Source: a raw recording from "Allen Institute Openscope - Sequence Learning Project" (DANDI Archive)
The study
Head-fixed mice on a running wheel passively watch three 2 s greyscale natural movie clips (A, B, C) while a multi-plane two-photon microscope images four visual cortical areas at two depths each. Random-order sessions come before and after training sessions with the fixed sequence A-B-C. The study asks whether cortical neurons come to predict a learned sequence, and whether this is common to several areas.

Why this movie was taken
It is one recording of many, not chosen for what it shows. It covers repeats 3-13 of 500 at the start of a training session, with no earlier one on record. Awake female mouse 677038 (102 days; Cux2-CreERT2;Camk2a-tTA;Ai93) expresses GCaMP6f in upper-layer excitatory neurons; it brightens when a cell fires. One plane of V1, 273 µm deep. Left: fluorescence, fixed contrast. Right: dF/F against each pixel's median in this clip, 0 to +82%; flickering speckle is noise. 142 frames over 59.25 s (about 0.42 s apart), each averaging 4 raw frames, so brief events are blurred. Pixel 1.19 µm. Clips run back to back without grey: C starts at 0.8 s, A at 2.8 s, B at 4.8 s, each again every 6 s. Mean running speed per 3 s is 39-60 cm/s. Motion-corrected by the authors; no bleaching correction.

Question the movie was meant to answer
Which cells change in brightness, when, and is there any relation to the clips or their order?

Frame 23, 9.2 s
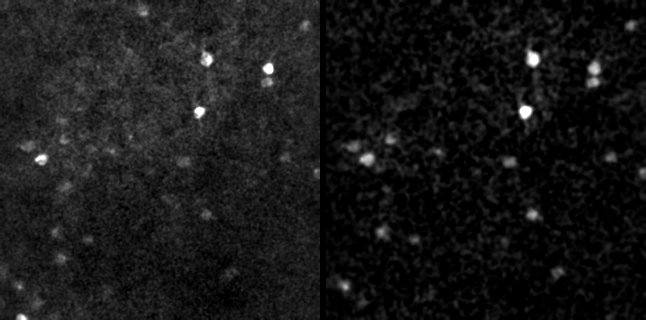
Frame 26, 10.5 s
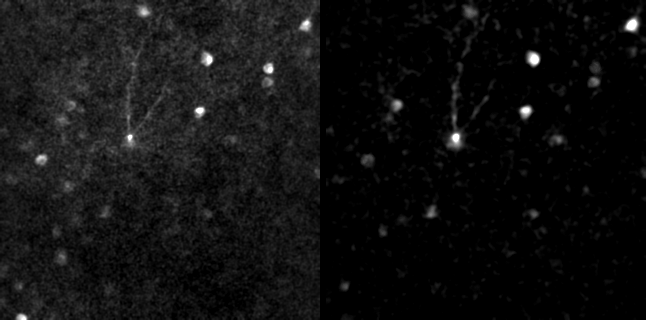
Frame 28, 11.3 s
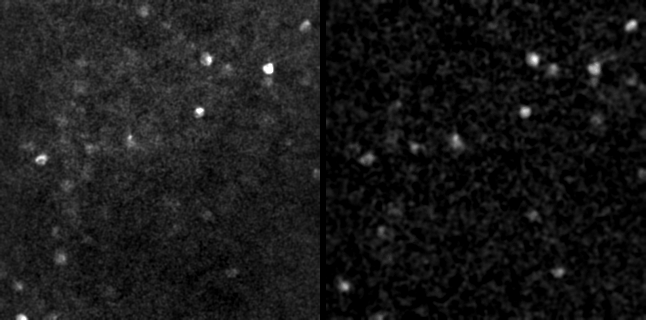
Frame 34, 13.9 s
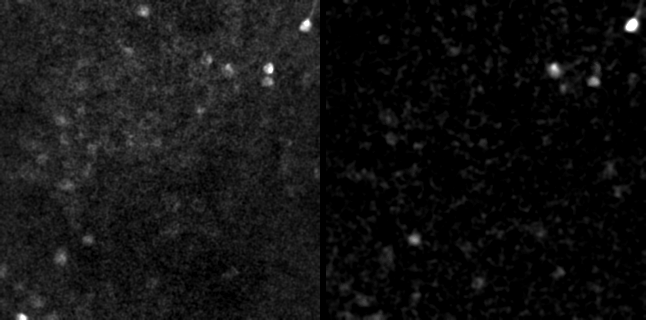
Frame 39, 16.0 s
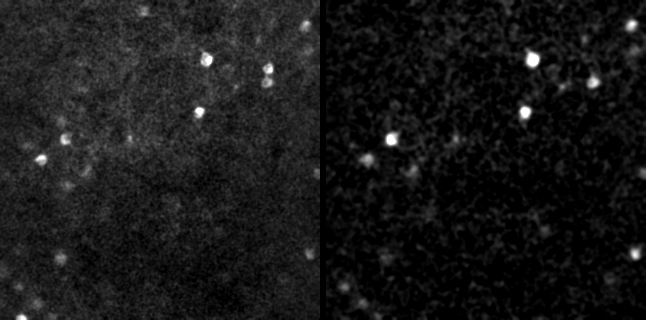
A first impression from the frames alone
A short process lights one frame before the soma it appears to join. Frames: at 11.3 s a small spot stands out while the flank soma is near its median. At 11.8 s that soma is very bright and a thin process runs from it through the same place. At about 35.3 s a spot near this position lights with no clear flank soma. Inference: a local dendritic event (NMDA or calcium spike, clustered input) may have come before somatic firing in one showing and failed to trigger it in another. Established: back-propagating spikes would light soma and proximal dendrite together, and thin dendrites rise faster than somata. The spot may also belong to another cell crossing the plane, and a weak somatic rise could be hidden by the 0.42 s averaging. One lead event is a candidate only.

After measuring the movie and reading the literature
Early spot is probably a neighbouring cell's edge
A spot that once brightened just before a nearby nerve cell fired looks like a signal in that cell's branch, but it is probably the edge of a second cell that the branch crosses, because a whole cell body lit at that place in a recording of the same field eleven days later.

The first reader saw a segment beside a flank neuron brighten before that neuron fired, and suggested a dendritic event that once preceded, and once failed to trigger, the soma. Two tests this needs could not be run: unaveraged frames for the order, and a z-stack for identity.

The timing is real, for one event. The spot rises at frame 27 and the soma jumps at 29, a lead of two averaged frames. Of three spot episodes one leads the flank cell, one starts with it (frame 22) and one occurs without it (frame 85); one of five flank events is led. Drift is 0.2 px or less and equally large negative excursions are almost absent. The soma is already slightly raised at 27-28.

A thin flank-cell neurite really does run through the spot, even when the spot's own frames are removed. But spot and neurite look like different structures. At frames 27-28 the spot reads 310-370 units while the points nearest the soma stay near zero; in three full flank events the neurite reads 70-130 throughout. The spot is a compact cap, not a line, and its excess vanishes in those three events.

In a recording of the same field eleven days later, a whole soma lights at the spot's position in one episode while the flank cell is silent. A cell body therefore exists there within registration error. That the first-day plane clipped its edge is inference; it could also be the lower neighbour, whose footprint fits as well after a larger shift. The flank cell's four later episodes without the spot are not evidence, because its neurite is not clearly visible in that plane.

Some measurements lean the other way. Spot and flank traces correlate at 0.42 (p 0.007), some of it expected from the crossing neurite. After regression a lead of one or two frames remains at p about 0.02, uncorrected over five lags and possibly carried by one event. The frame-85 spot is thin. I therefore put overlap of a second soma at about 78%, another cell's process at 12% and a local dendritic event at 7-8%.

Projection through the focal depth is the likely source of the appearance. Four-frame averaging blurs the order but does not create a two-frame lead. The minute shown holds too few events for a rate.

The record has no relevant result and I found no associated paper. The nearest paper opened, PMC6974354, already describes this trap in densely labelled tissue, so little is new.

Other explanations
R1. Local dendritic (NMDA or calcium) event in the flank neurite before the soma, about 8%. For: a flank neurite runs there; leads of 1-2 frames have p about 0.02 uncorrected; soma slightly up at f27-28. Against: cap shape, brighter than in full somatic events, no consistent signal nearest the soma, 1 lead only, a soma at that place on day 113.
R2. Neurite, bouton or spine cluster of a third cell, about 12%. For: thin shape at f85. Against: compact cap at f27-28 and the day-113 soma.
R3. Part of the lower cell at (92,152): a sub-case of the best explanation. For: its footprint fits the day-113 soma after a shift. Against: it reads 0.2, -0.2, -0.1 at f27-29.
R4. Noise, motion or display scaling, under 1%.
R5. Early somatic rise hidden by 4-frame averaging, about 1% as the whole explanation: the lead spans two averaged frames, although the soma's small rise at f27-28 is seen.

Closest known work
Nearest: PMC6974354 (opened, passages). V1 L5 apical tufts; only 1.4% of tuft events lack a somatic event, and it warns that with dense labelling, processes of other neurons produce false local dendritic signals. Same: the pitfall. Differs: sparse labelled, reconstructed L5 tufts. Nothing is left as new beyond one more likely example in dense L2/3 label.
PMC6821494 (opened, passages): traced L2/3 and L5 dendrites with soma or trunk reference at 15 Hz; most transients coincide with global events, some branch-specific. Differs: traced arbors, sparse label.
PMC5823956 (FISSA, opened, passages): overlapping somata and neurites mix in one ROI through the Z-elongated point spread function. A toolbox with simulations.
PMC6664352 (review, opened, passages): reading dendritic calcium as bAPs or regenerative events.
PMC10192216 (not opened, abstract only): OpenScope somata and apical dendrites over days.

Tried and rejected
- Field-wide test of small spots leading bright soma onsets at 12-35 px: 1 of 27 onsets led, against 2.4 expected after time shifts (95% range 0-6); 5 at the opposite lag. The flank lead itself need not be among the 27, so this speaks only to the field.
- NMF of the patch: the spot did not separate as a component, so it is not used.
- rec_16014647: spot not active, uninformative on identity.
- My earlier use of flank firing without the spot on day 113 as evidence against a dendritic event is withdrawn, because the neurite is not clearly visible there.
- Raw 10 Hz frames, a z-stack and the other repeats were not available.

